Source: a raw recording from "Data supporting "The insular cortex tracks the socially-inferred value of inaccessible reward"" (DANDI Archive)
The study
The authors image the anterior insular cortex of male mice that learned that a cue predicts a chocolate milkshake. On separate days the cue comes with the reward out of reach while three, one or no other mice can get it. A touch and pain test follows each session. They ask how the insula represents a reward only others can reach, and whether exclusion changes responses to pain.

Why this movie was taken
It is one of many such recordings, here from the test after a tone-only control session (no mouse can reach the milkshake). It was not chosen for what it shows and may be uneventful. Awake wild-type C57BL/6J male Cage20-M4, lowest rank in its cage; one-photon miniscope through a GRIN lens; GCaMP7f brightens when neurons are active. Left: fluorescence, fixed contrast. Right: dF/F of the same field against each pixel's 25th percentile in the clip, -6.7% (black) to +65% (white). The 59.67 s clip starts 12.6 min into a 22 min recording; 180 frames about 0.33 s apart, each averaging 5 raw frames. Pinpricks at 14.8 s and 59.4 s (approximate; almost nothing follows the second). Stored motion-corrected and apparently spatially filtered: dF/F is relative and dark halos may be artefacts. Scale and orientation unknown.

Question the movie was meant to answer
Does activity in the field change around the pinprick, and if so where, when and in which direction, compared with activity at other times?

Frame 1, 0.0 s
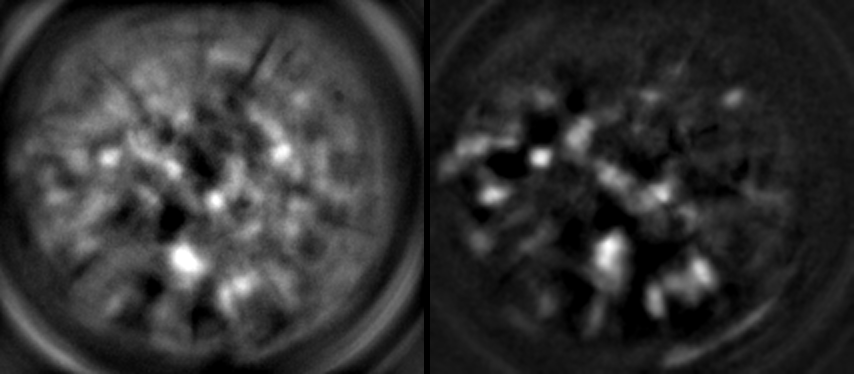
The anterior insular cortex combines signals about the body, including pain and taste, with motivation and social context, and here its neurons are seen through a GRIN lens in an awake, low-ranking mouse. When a neuron fires, calcium enters through voltage-gated channels and binds GCaMP7f, which brightens within a fraction of a second and fades more slowly, so each glow reports recent spiking rather than single spikes. Somata, overlapping dendrites and out-of-focus neuropil all contribute, and the thin dark lines crossing the tissue are probably blood vessels absorbing light. A pinprick excites skin nociceptors, whose signals reach the insula largely through spinal cord and thalamus; the coming one, at about 14.8 s, tests whether this network responds beyond its own ongoing activity.

That ongoing activity is already considerable. Nearly 15 s before the stimulus, a scattered subset of sources stands well above its own low level in dF/F: a compact, probably single cell, a chain of sources through the centre, and larger patches below it that may merge several cells. Much of the remaining tissue is near baseline. The black gaps beside active sources may be filtering artefacts, so they are not evidence of inhibition. Any pinprick response must therefore be judged against this spontaneous, patchy firing.

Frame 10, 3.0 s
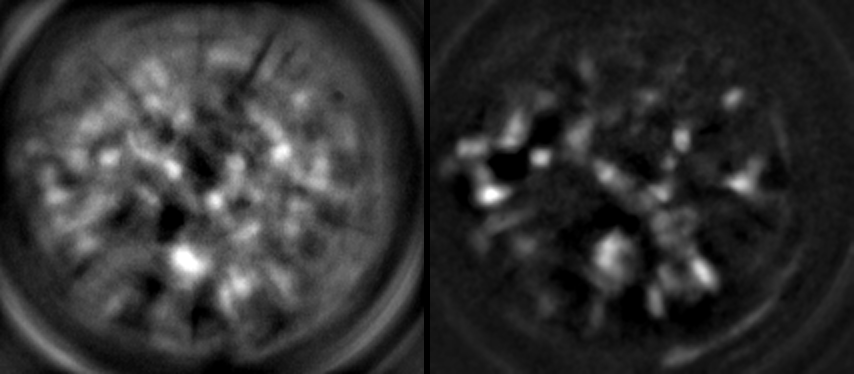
Insular activity is shifting between sources rather than rising or falling as a whole, nearly 12 s before the pinprick. A branched source toward one edge of the field climbs steadily from about 0.3 s to nearly 3 s, and a faint ring-like source beyond the central chain brightens over the same seconds. A compact oval source, probably a single cell, emerges near 2 s and is clear by 2.7 s. Another source strengthens among the active group on the opposite side. Meanwhile the compact cell seen earlier and the large patch dim, as does most of the central chain after one member brightens briefly.

The branched source's rise over more than 2 s is slower than GCaMP7f's response to a brief burst, so its neurons probably kept firing and calcium accumulated. The dimming elsewhere is smooth and similar in several sources, at roughly 7 to 10% of the signal per second. It could reflect slow calcium clearance as much as falling firing. The branches could be proximal dendrites or overlapping cells. Some onsets coincide, but others lag by about 2 s, so one shared input to all is unlikely. Single sources can therefore switch on within seconds unprompted by the pinprick, so one such rise after it would be weak evidence of a response.

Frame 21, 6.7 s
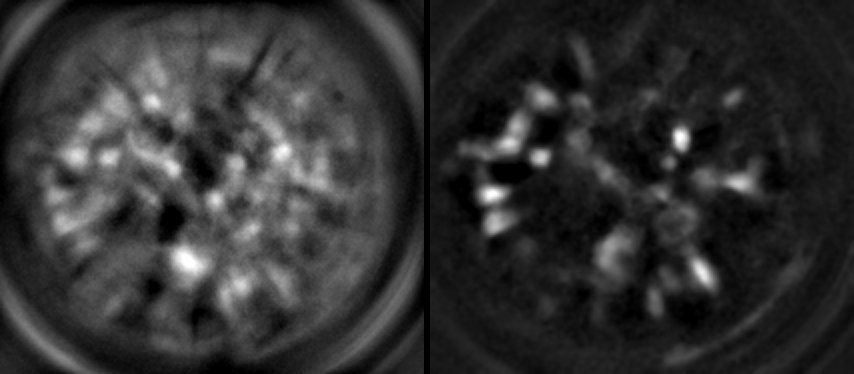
Insular activity keeps redistributing, still 8 s before the pinprick. The oval source that emerged at about 2 s climbs to a peak near 5 s and has begun to fade slightly by 6.7 s. Its steep rise over about 3 s suggests firing for much of that time; the slow start of its fall does not show whether firing continues, because sources that dim here do so over many seconds. The compact cell that had been dimming brightens again by about 4.3 s, almost to its starting level, so a new burst probably adds calcium before its decline resumes.

New recruitment is concentrated in the already active group on the opposite side: one elongated source builds from 2 to 3 s onward, and another nearby starts only at about 5 s and is prominent by 6.7 s. These neighbours might share input or excite one another, but their onsets 2 to 3 s apart argue against one synchronous drive, and overlapping light could exaggerate the clustering.

The central chain and large patch continue to fade. The patch dims unevenly, leaving a brighter curved part, which supports the idea that it merges several cells or processes with different activity.

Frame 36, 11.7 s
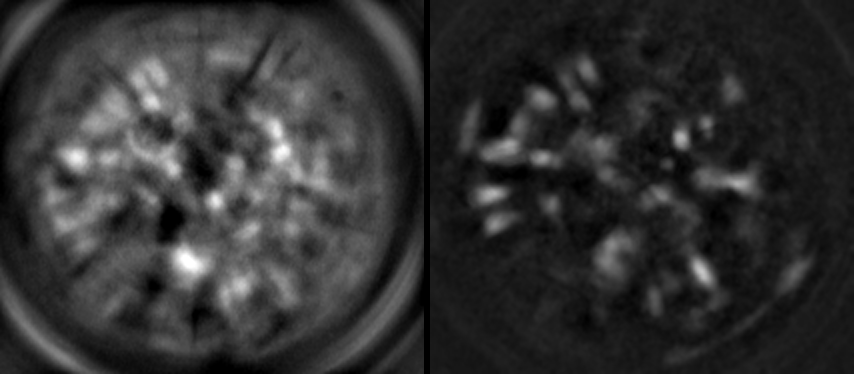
Insular activity is settling at its strongest sources while weaker ones take over, still about 3 s before the pinprick. The oval cell, the branched source and the two bright neighbours in the opposite group all dim smoothly over the 5 s, the oval cell by about a third. Such similar slow declines are far longer than jGCaMP7f's half-decay of about 0.3 s in fly visual neurons (PMC10060165). They could mean firing that wanes gradually, but slow calcium clearance or heavy indicator loading would slow every source alike, so the fade is a poor guide to when each neuron stopped.

Meanwhile, an elongated source near the upper edge sharpens by 8.3 s. A diffuse glow beside the fading central chain builds until about 10 s and then sinks slightly; its blurred outline suggests neuropil or out-of-focus cells. Small sources beside the oval cell and below the compact cell appear around 9 to 10 s.

Between 10.3 and 11.7 s, several separated sources begin to rise together. One lies next to the round compact cell, which itself keeps fading, so the pair looks like one elongated body. These rises are clear in raw fluorescence while the tissue hardly shifts, so they are probably real calcium signals. Shared input is possible, but independent firing could also cluster this much.

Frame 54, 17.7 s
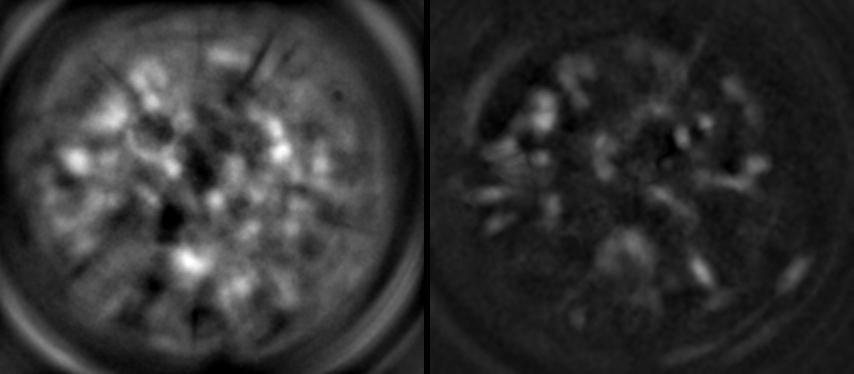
The insula shows no field-wide surge after the pinprick at about 14.8 s. A cluster of rises that began before it, including sources near the upper edge and the branched source's tip, has already peaked by 13 to 14.7 s. Active sources then lose signal at about the same rate after the pinprick as before it, roughly 8% per second, so their dimming is not evidence of pain-evoked suppression. New rises are as sparse in the 3 s after the stimulus as in the 3 s before it.

The clearest new activity is one compact source in the opposite group, just below an already active one. It makes a small step from about 14.3 s, around or just before the approximate stimulus time, and a much larger climb from 16.0 s, in raw fluorescence too, so one or a few neurons have probably begun firing. Two weaker sources, one beside the centre and one near the lower edge, start at about 16.5 s. A lag of more than 1 s is long for direct nociceptive input; later arousal or a withdrawal movement could drive these rises, but so could chance, since similar ones occurred unprompted.

A very small, one-frame tissue shift at 15.3 s, the largest so far, may come from the mouse reacting to the pinprick. Its size is too small to explain the later rises. The large patch is reshaped by 17.7 s, and faint vessel and rim outlines suggest slight residual movement.

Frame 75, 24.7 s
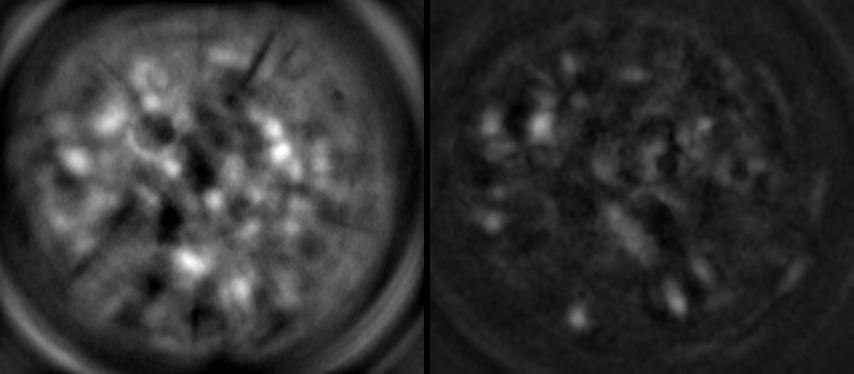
The insula remains in its patchy, rotating pattern 3 to 10 s after the pinprick, with no delayed field-wide surge. The compact source that switched on after the stimulus peaks around 18.3 to 20 s, declines until 23 s and rises again by 24 s. The second rise is centred slightly to one side, so it may belong to an overlapping neighbour; either way it means renewed firing, whereas the slow decline between the two does not. This does not tie the source to pain, because the compact cell also brightened twice before the pinprick.

Its neighbours follow different courses. One strengthens mildly until about 20 to 21 s and then fades, while another climbs in steps from about 20 to 22 s. The branched source and the oval cell dim. Two compact sources near the lower margin, one beside the still-fading edge source, rise from about 22 to 23 s. At the centre, a formerly quiet source rises for the first time between 21 and 23 s. Such staggered onsets, 6 s or more after the stimulus, suggest separate recruitment rather than one nociceptive volley.

A diagonal band emerges beside the large patch between 21 and 23 s. It also gains raw fluorescence while the patch keeps fading, so newly active cells or processes explain it better than tissue movement.

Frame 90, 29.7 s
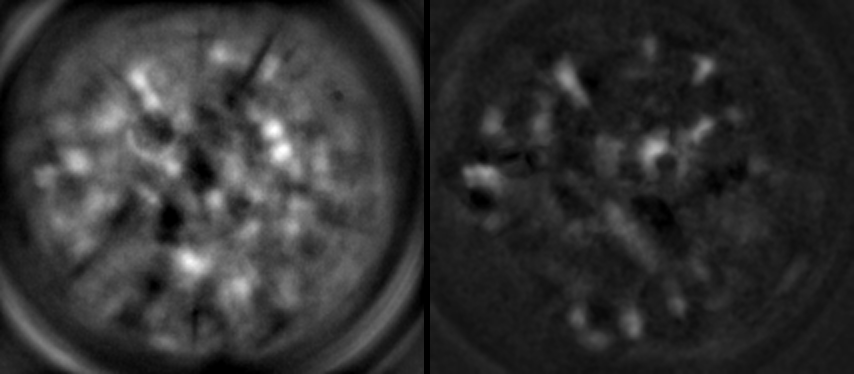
The insula recruits a widely spaced set of sources 10 to 15 s after the pinprick, while many previously active ones fade. Between about 24.7 and 27.3 s, the central source makes a second, larger step, its elongated neighbour brightens again, and an elongated source near the upper edge and a compact one across the large vessel switch on. The onsets fall within 1 to 2 s of each other, so a shared input such as arousal or movement is possible. The rate of new onsets is no higher than in the cluster 3 to 4 s before the pinprick, however, so independent firing could produce the same coincidence. At 10 s after the stimulus, a direct nociceptive volley is unlikely.

The courses then diverge: the central pair dims slightly after about 28 s, while the upper-edge source takes a further step up to about 29 s, which does imply renewed firing. A source at the field's side margin switches on between 27.3 and 28.7 s, and two small ones emerge opposite the upper-edge source by 29.7 s. These rises also appear in raw fluorescence while the tissue barely moves, favouring real calcium signals.

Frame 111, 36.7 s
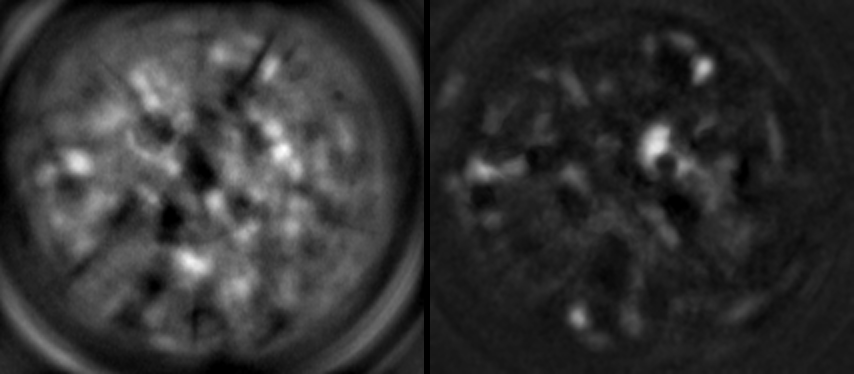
The insular sources that rose together 10 to 15 s after the pinprick now part ways, which weakens the case for a lasting shared drive. The central source rises slightly to 32 s, dips by 34 s, then brightens sharply between 34.3 and 36.7 s, while its elongated neighbour and the upper-edge source fade. The compact source across the vessel makes further upward steps. The central neurons probably resumed firing: the source sits in a dark part of the field and so looks inconspicuous in raw fluorescence, but its raw signal has risen by more than half since 24.7 s.

At the side margin, the outer source climbs again to peaks at about 33 and 35 s, then weakens as signal appears in the formerly dark gap beside it. An adjacent raw-fluorescence spot brightens from about 35 s; it is the same spot that lit up at 11 to 13 s, so a neighbouring cell is probably firing again. The tissue shifts far too little to create this. Opposite the upper edge, a compact source that had been fading rises again by 34.7 s while its small neighbours dim, and a faint source between the side margin and the centre starts at about 36 s. With the pinprick about 22 s past, this resembles ongoing turnover.

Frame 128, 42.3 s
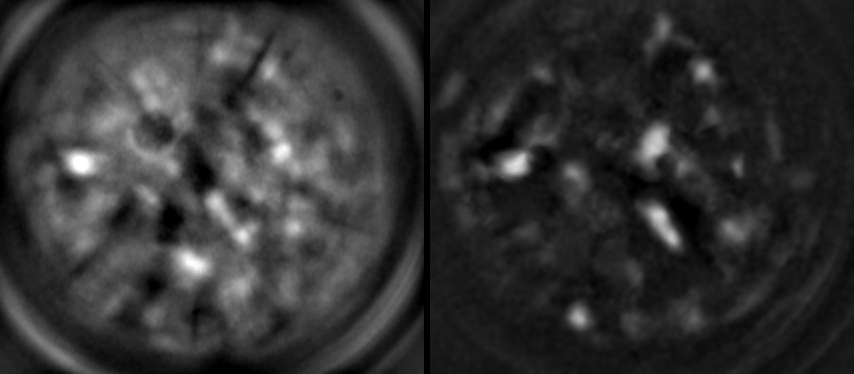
Two widely separated groups of insular neurons become strongly active 22 to 28 s after the pinprick, while the rest of the field rotates more weakly. At the side margin, the outer source fades as its inner neighbour, rising since about 35 s, climbs to a peak near 41 s. The neighbour brightens markedly in raw fluorescence while the vessels stay in place, so its neurons are firing strongly. The outer source's fall is less certain: it is steeper than other declines here, but the dark halo that spatial filtering leaves around a very bright cell would lower it too, so the pair does not prove that activity was handed over.

Below the central source, an elongated source rises mainly between 36.7 and 39.3 s, and its far end takes another step at about 41 s, also in raw fluorescence; it could be an elongated cell with a dendrite, or overlapping cells. A rounded source between the side margin and the centre rises from 36 to 38 s as well. These overlapping rises might reflect shared input, but the central source slowly dims until about 41.7 s, so any drive is selective. Several other separated sources, including a diffuse one beyond the elongated one, step up together at about 40.3 to 41 s. Such strong activity so long after the stimulus makes the modest post-pinprick rise harder to attribute to pain.

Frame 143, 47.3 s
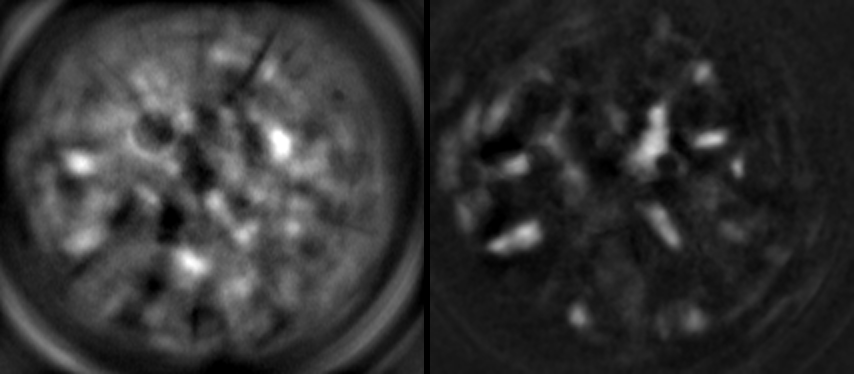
Insular activity moves to new neurons 28 to 33 s after the pinprick, again in a staggered order. Below the side-margin pair, a compact source appears by 43.3 s, strengthens, then lengthens toward the margin from about 45.7 s. This may be a neighbouring cell or process joining in. On the opposite side of the central source, another source is barely visible at 44.7 s but strong by 46.7 s. Both also brighten in raw fluorescence while the vessels hold position, so increased firing is more likely than movement.

The central source reverses its slow dimming and peaks near 44.7 s, then gains a second lobe by 45.7 s, probably an adjacent cell or dendrite becoming active. The lobe's raw fluorescence rises by about three quarters, so this is a real calcium signal although it starts from dark tissue. Meanwhile, the inner side-margin source and the elongated source dim smoothly and slowly, as other sources have after their peaks, so their fading need not track how long they fire. With no stimulus nearby, these strong rises add to the evidence that the earlier post-pinprick rise falls within the network's ongoing activity.

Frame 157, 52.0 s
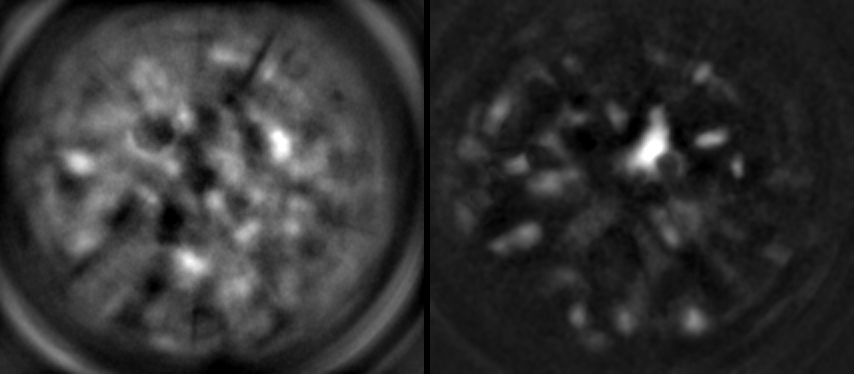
The central insular neurons fire more strongly again, 37 s after the pinprick and 7 s before the next, while most sources recruited earlier fade. The central source dims slightly until about 49.7 s, then its main body climbs steeply from 50.3 to 52.0 s, in raw fluorescence as well. Its second lobe does not share this surge, supporting the idea that the lobe is a separate cell or a dendrite. The dF/F reaches the display ceiling at 52.0 s, so the top of the rise cannot be read from it. Beside the lobe, a compact source has switched on by 48.3 s and then fades.

The elongated source below the centre, both sources toward the side margin and, more mildly, the one on the opposite side fade over seconds, which mainly shows slow signal decay without enough new firing to offset it. Diffuse glows build from about 49.7 s beside the elongated source and between the side sources and the centre, probably neuropil or out-of-focus cells. Near the lower edge, one compact source emerges and its neighbour strengthens. The vessels hold position, so gross movement is unlikely. A rise this strong without a pinprick further raises the bar for calling any rise pain-evoked.

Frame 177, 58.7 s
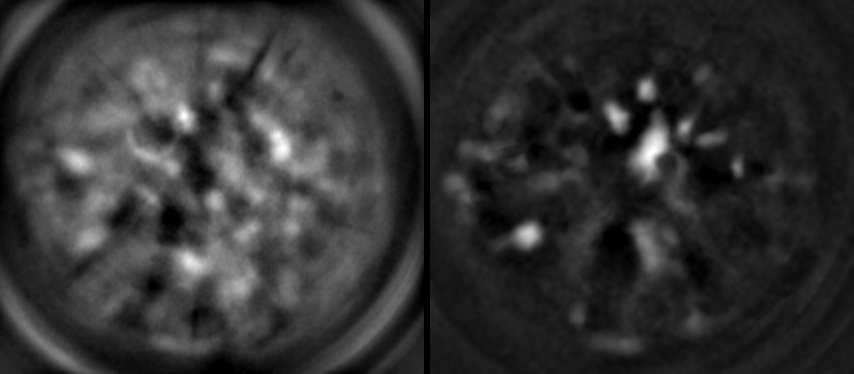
Insular activity passes to another set of neurons in the last 4 s before the second pinprick. Near the central source, the compact source that switched on at about 48 s rises again from 55.3 s and is strong by 56.3 to 57.7 s, a second appears at 56.3 s, and a third at about 57.3 s. The first also brightens clearly in raw fluorescence, so its neurons have probably increased firing. The third partly overlaps the place where the oval cell was active at the start, but its centre is offset, so it may be a neighbouring cell. The compact source below the side-margin pair dims until about 55.7 s, then rebrightens while its extension fades, which favours the extension being a separate cell or process.

The central source peaks near 53 s and declines slowly. A broader source below it builds until about 55 to 56 s, then weakens only slightly. A faint rim band suggests slight movement, but the vessels hold position.

These rises precede the approximate 59.4 s stimulus, so they are probably not evoked by it; anticipation of the experimenter is possible but untested. They approach the rise after the first pinprick in size, leaving no clear pain response distinguishable from ongoing activity.

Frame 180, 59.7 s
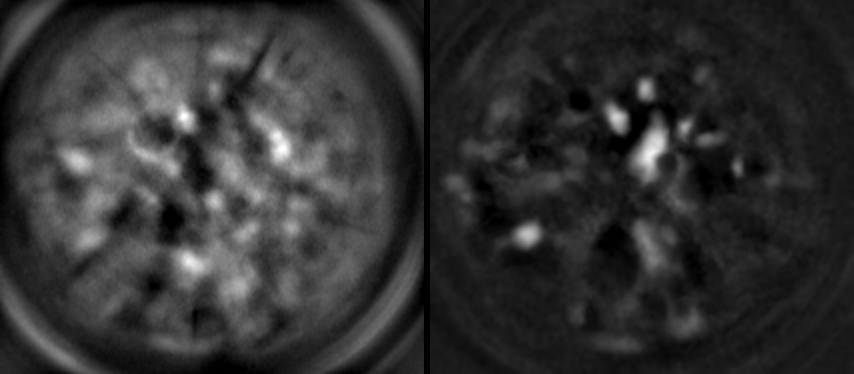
The insula barely changes across the second pinprick, and the clip ends only about 0.3 s after its approximate time, too soon to judge a response. The central source, its compact neighbours and the broader source below it hold nearly steady, while the compact source below the side-margin pair dims slightly. Because calcium signals here fade over many seconds, this persistence mostly reflects earlier firing and says little about spiking at this moment.

One diffuse source near the lower edge brightens mildly over the last two frames. The earlier of these lies at the approximate stimulus time, so the onset cannot be placed before or after the pinprick, and the rise is no larger than ordinary turnover.

For the clip as a whole, only the first pinprick is informative. It was followed by no field-wide surge or drop. New rises were no more frequent in the 3 s after it than in the 3 s before, and the one strong local rise was matched by rises far from any stimulus. A small response in particular neurons remains possible; detecting it would require tracking the same cells over repeated pinpricks.

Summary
The anterior insula combines bodily signals, including pain, with motivation and social context. GCaMP7f reports spiking through calcium entry, with neuropil and overlapping cells blurring the sources. Throughout the minute, activity was sparse and patchy, and it moved between groups of neurons instead of rising or falling together. Most sources rose within 1 to 3 s and then lost signal smoothly at about 7 to 8% per second, so a glow outlived its rise by many seconds. At 0 s, a compact cell, a central chain and a large patch dominated. By 2 to 7 s an oval cell and a branched source had taken over, then faded. Several separated sources rose at 10 to 13 s, before the pinprick. After the pinprick at 14.8 s, most sources kept dimming, while one compact source climbed from 16.0 s. The centre and other separated sources rose at 21 to 27 s. Strong activity followed at the side margin and below the centre (35 to 42 s), in further sources (43 to 48 s), centrally (50 to 53 s) and in compact neighbours (55 to 58 s). By 59.7 s the dominant sources were largely different from those at 0 s.

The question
The movie answers this partly. Activity changed around the first pinprick, but not in a way distinguishable from other times. Among 77 sources, 5 new rises began in the 3 s before the pinprick and 5 in the 3 s after, against an average of 7.7 per 3 s over the clip. New rises were sparse from about 13 to 19 s, a lull that began before the stimulus and is within chance. Dimming sources lost signal at the same rate before and after, about 8% per second, so there is no sign of suppression. One compact source in the group opposite the branched source climbed strongly from 16.0 s, also in raw fluorescence, after a small step at about 14.3 s; two weaker sources followed at about 16.5 s. Comparable rises occurred before the stimulus (0 to 7 s) and long after it (35 to 53 s). The clip's largest brief tissue shift, still tiny, came at 15.3 s and may be the mouse's reaction. The second pinprick leaves only about 0.3 s and is uninformative. One usable trial cannot exclude a small, cell-specific or variable response.

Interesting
1. At the side margin, the outer source faded as its inner neighbour rose (35 to 41 s). This could reflect local inhibition, but passive decay plus the dark halo that filtering leaves around a bright cell could explain the fall: the outer source also dipped when the inner one lit at 11 to 13 s. Confidence in a true handover is low. Cell extraction from unfiltered data and two-photon imaging would test it.

2. Nearly all sources faded slowly, with typical time constants of about 10 to 19 s, and sources in three other movies from the dataset behaved similarly. jGCaMP7f's half-decay was about 0.3 s in fly visual neurons (PMC10060165). The slow fade is well supported; its cause is unknown. Firing that wanes over seconds could help the insula hold a bodily or motivational state, but slow calcium clearance, heavy indicator expression or processing would slow all sources alike. Simultaneous electrophysiology, or decay after a known brief burst, would separate these.

3. Separated sources sometimes rose within a second or two of each other, as at 10 to 12 s, 25 to 27 s and 40 to 41 s. Arousal, movement or another shared input could recruit such groups, but clusters of this size also appear when onset times are shuffled. Confidence is low. Pupil and body tracking, with searches for repeated co-activation across the session, would test it.

